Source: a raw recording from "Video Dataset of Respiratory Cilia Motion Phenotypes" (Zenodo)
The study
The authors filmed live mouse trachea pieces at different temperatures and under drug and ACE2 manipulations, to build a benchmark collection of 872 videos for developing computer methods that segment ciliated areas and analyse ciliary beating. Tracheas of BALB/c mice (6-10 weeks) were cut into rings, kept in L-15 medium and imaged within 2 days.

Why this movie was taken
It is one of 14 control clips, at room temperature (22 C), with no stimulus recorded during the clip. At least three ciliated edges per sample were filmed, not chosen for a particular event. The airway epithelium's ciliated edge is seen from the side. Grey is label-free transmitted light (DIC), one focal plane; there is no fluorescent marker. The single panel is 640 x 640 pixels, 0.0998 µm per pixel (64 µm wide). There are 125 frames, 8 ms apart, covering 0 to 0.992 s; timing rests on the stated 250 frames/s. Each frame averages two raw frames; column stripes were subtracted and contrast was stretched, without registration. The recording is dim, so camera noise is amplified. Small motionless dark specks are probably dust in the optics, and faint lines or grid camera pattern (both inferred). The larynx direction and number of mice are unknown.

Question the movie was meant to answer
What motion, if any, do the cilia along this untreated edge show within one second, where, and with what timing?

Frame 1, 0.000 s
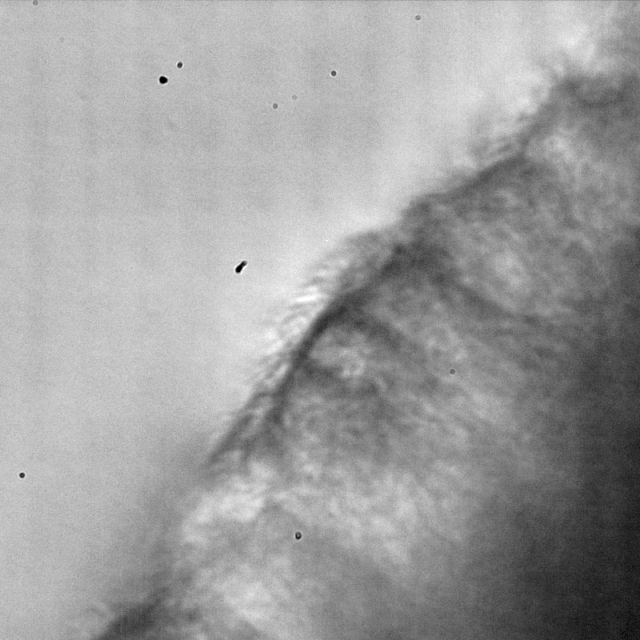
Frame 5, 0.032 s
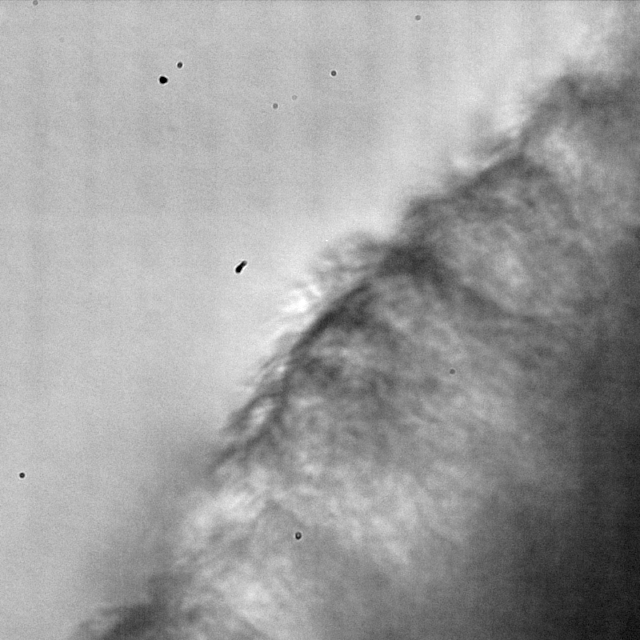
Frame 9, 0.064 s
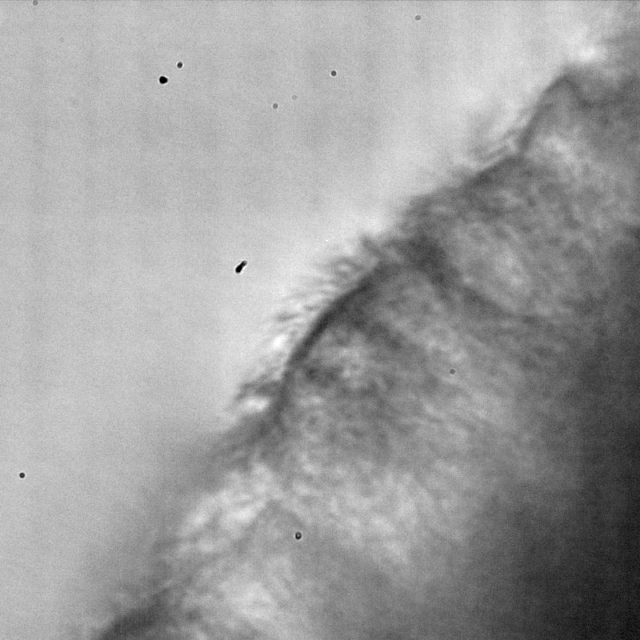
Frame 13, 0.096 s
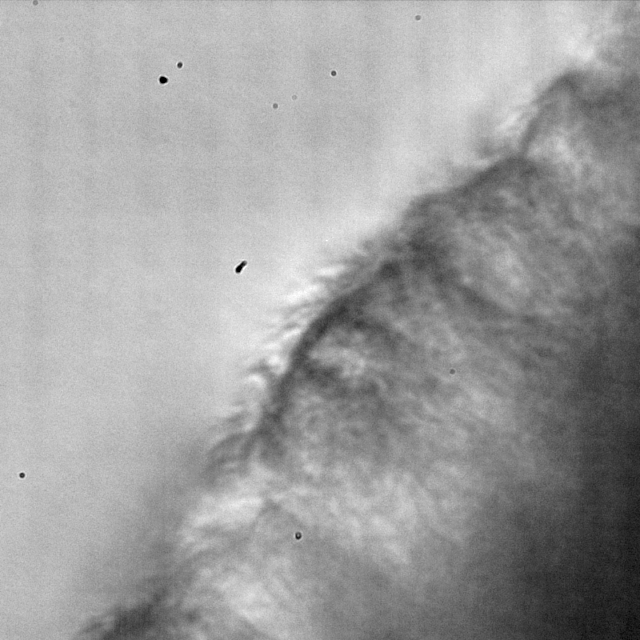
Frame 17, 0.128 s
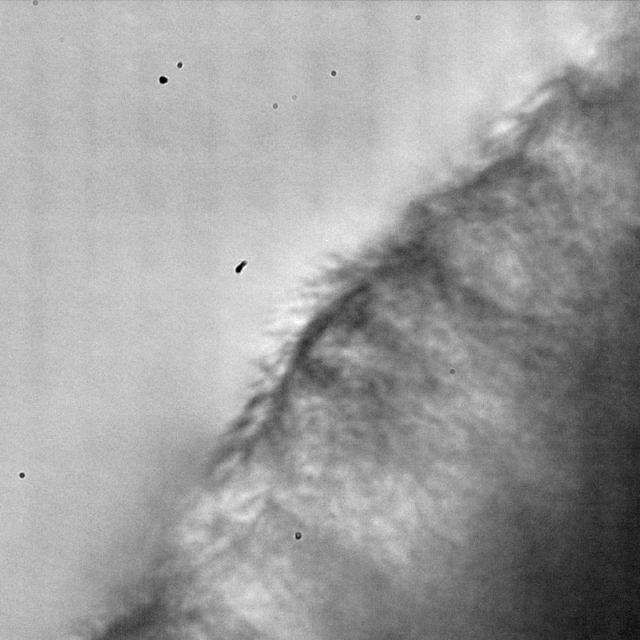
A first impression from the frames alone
Mid/upper-bulge cilia repeat every ~280 ms, possibly a 2:3 locked pattern rather than two unrelated rates. Seen: the upper- and mid-bulge cilia raise a tall curled canopy near 0.01, 0.30, 0.58 and 0.85 s and hold other postures between, while the adjacent lower flank repeats every ~128 ms. The earlier notes give components near 3.6, 7 and 10-11 Hz. Inference not made in the notes: these lie close to a 1:2:3 series (280, 140 and 93 ms). They could therefore be harmonics of one compound waveform that truly repeats every 280 ms, or two groups locked 2:3, meeting in the same posture once per 280 ms. Unlocked groups that happen to beat against each other would drift out of this relation. Established: hydrodynamic coupling can phase-lock cilia with similar rates, whereas stable higher-order locking would be less expected. A slow-beating cell behind the focal plane, or a simple coincidence given ~1 Hz resolution in a 1 s clip, remains possible.

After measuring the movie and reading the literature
A slow-beating ciliary patch among faster neighbours
In one clip of untreated mouse windpipe, an 11-micrometre stretch of cilia repeats its motion every 0.28 seconds, about half as often as cilia beside it; whether it is locked to an even faster motion in the same place cannot be told from one second of film.

The decisive test, whether slow and fast motions keep a fixed phase over many cycles, cannot be run on one second of film. What follows concerns one stretch of one field.

The first reader saw a tall canopy return every ~280 ms and suggested either one compound waveform or two groups locked 2:3. The timing is right, the compound waveform remains possible, and 2:3 locking is not supported.

The repeat is real. A 3.3-3.9 Hz component is strongest in 11 of 13 bulge windows and nowhere else among 57 along the edge. All six pairs of 280 ms cycles resemble each other in the slow core, and all six in the upper canopy. Mid-bulge recurrence exceeds a randomised null (0.48 against 0.36), while the flank a few micrometres away repeats every 128 ms. Drift, duplicated frames, contrast curve and lamp flicker do not explain it; averaging raw frames in pairs could not create a local slow rhythm from any plausible beat.

Groups at 7.2 and 10.8 Hz merely meeting every 280 ms should leave little 3.6 Hz signal. Mixing real lower-flank motion at those rates gave under 4% of variance at 3.58 Hz; the movie has 25-38% over s=200-300. Dark shafts swing out about once per 280 ms, and the first two harmonic shares resemble the ordinary beat next door. The simplest reading is a slow-beating group, with 7.2 Hz as its second harmonic. That one cell is responsible is inferred; no shaft was followed through a cycle.

The 10-11 Hz motion is less certain. It persists near the surface and in tissue below where slow motion is nearly absent. Its rate climbs from 9.8 to 11.0 Hz along the bulge while the slow rate hardly changes. In the slow core its repeatability falls from 0.53 to 0.10 over two slow cycles. These favour separate faster cilia. Against that, 9 of 13 windows have a ratio of 2.9-3.1, harmonic and free models fit equally well at s=225-300, paired dark dips keep their spacing, and a locked model is rejected in only one of three canopy regions. A true third harmonic, or 3:1 locking, is not excluded.

One of three other movies has a possible slow patch beside faster cilia, above null in one of two boxes; two are slow throughout.

The record gives one frequency per video. Slow cells out of step with neighbours are known in nNOS-knockout mouse trachea. A slow stretch in an explant up to two days old is ordinary in kind; why it is slow is untested.

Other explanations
1. One compound 280 ms waveform, the 10.7 Hz part being its third harmonic (~27%). For: 9 of 13 ratios near 3, equal fits, and paired dark dips keeping a 72-80 ms spacing in 3 of 3 complete cycles. Against: 10-11 Hz motion where 3.6 Hz is absent; 4 of 13 ratios at 2.77-2.80. This is the first reader's first alternative and is not excluded.
2. Slow group locked 3:1 to separate fast cilia (~8%). For: the same ratios; right of the bulge fast recurrence stays at 0.44 at 552 ms. Against: the gradient in the fast rate; in the slow core fast recurrence falls from 0.53 at 280 ms to 0.10 at 560 ms.
3. Groups at ~7 and ~10.7 Hz locked 2:3, or merely beating together (~4%). Against: no 140 ms recurrence, 7.2 Hz weaker than 3.6 Hz, synthetic mixtures make little 3.6 Hz. Direct mechanical contact between groups was not simulated.
4. Processing or optics (~1%): pair-averaging cannot make a local 3.6 Hz signal unless the source is near 121 or 129 Hz, implausible for cilia; gamma and flicker are excluded.
The remainder is other mixtures, such as several slow cells at different depths.

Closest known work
Nearest opened: PMC8008965 (passages read), mouse trachea explants. Wild-type cilia mostly beat in unison at 9.8 ± 0.84 Hz; nNOS-knockout cilia averaged 2.1 Hz, uncoordinated between neighbours, many very slow. Same: slow cilia out of step with neighbours, cell-level frequency maps. Differs: a mutant there, an untreated control here. Left as new: one local slow stretch in a control clip, and a near-integer ratio that is not shown to be locking.
PMC4199259 (passages read): mouse trachea in L-15 at 22-24 °C, 12.6 ± 2.3 Hz; shows 3.6 Hz is slow, not local.
PMC10394421 (passages read): per-pixel frequency maps in airway cultures; no integer-ratio claim in the passages read.
PMC8827335 (passages read): metachronal wave fields; ratios not treated in the passages read.
PMC7616080 (abstract only, a check, not opened): Chlamydomonas antiphase synchrony at equal frequency.
Ten queries found no n:m locking in airway cilia; that is a limited search.

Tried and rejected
- Locking test by sliding phase: 3 x slow against fast wandered 0.85-2.5 rad in four windows, without a null, so not decisive.
- Locked-null surrogates: rejected locking in 1 of 3 canopy regions only.
- Bicoherence: not attempted; about 3.5 slow cycles give too few independent segments.
- An independent 7 Hz group in the bulge: rejected.
- Slow repeat in tissue below the bulge: not above null (r 0.21, p=0.27).
- Following single shafts: not possible, overlapping and blurred.
- Final literature search refused, quota spent.

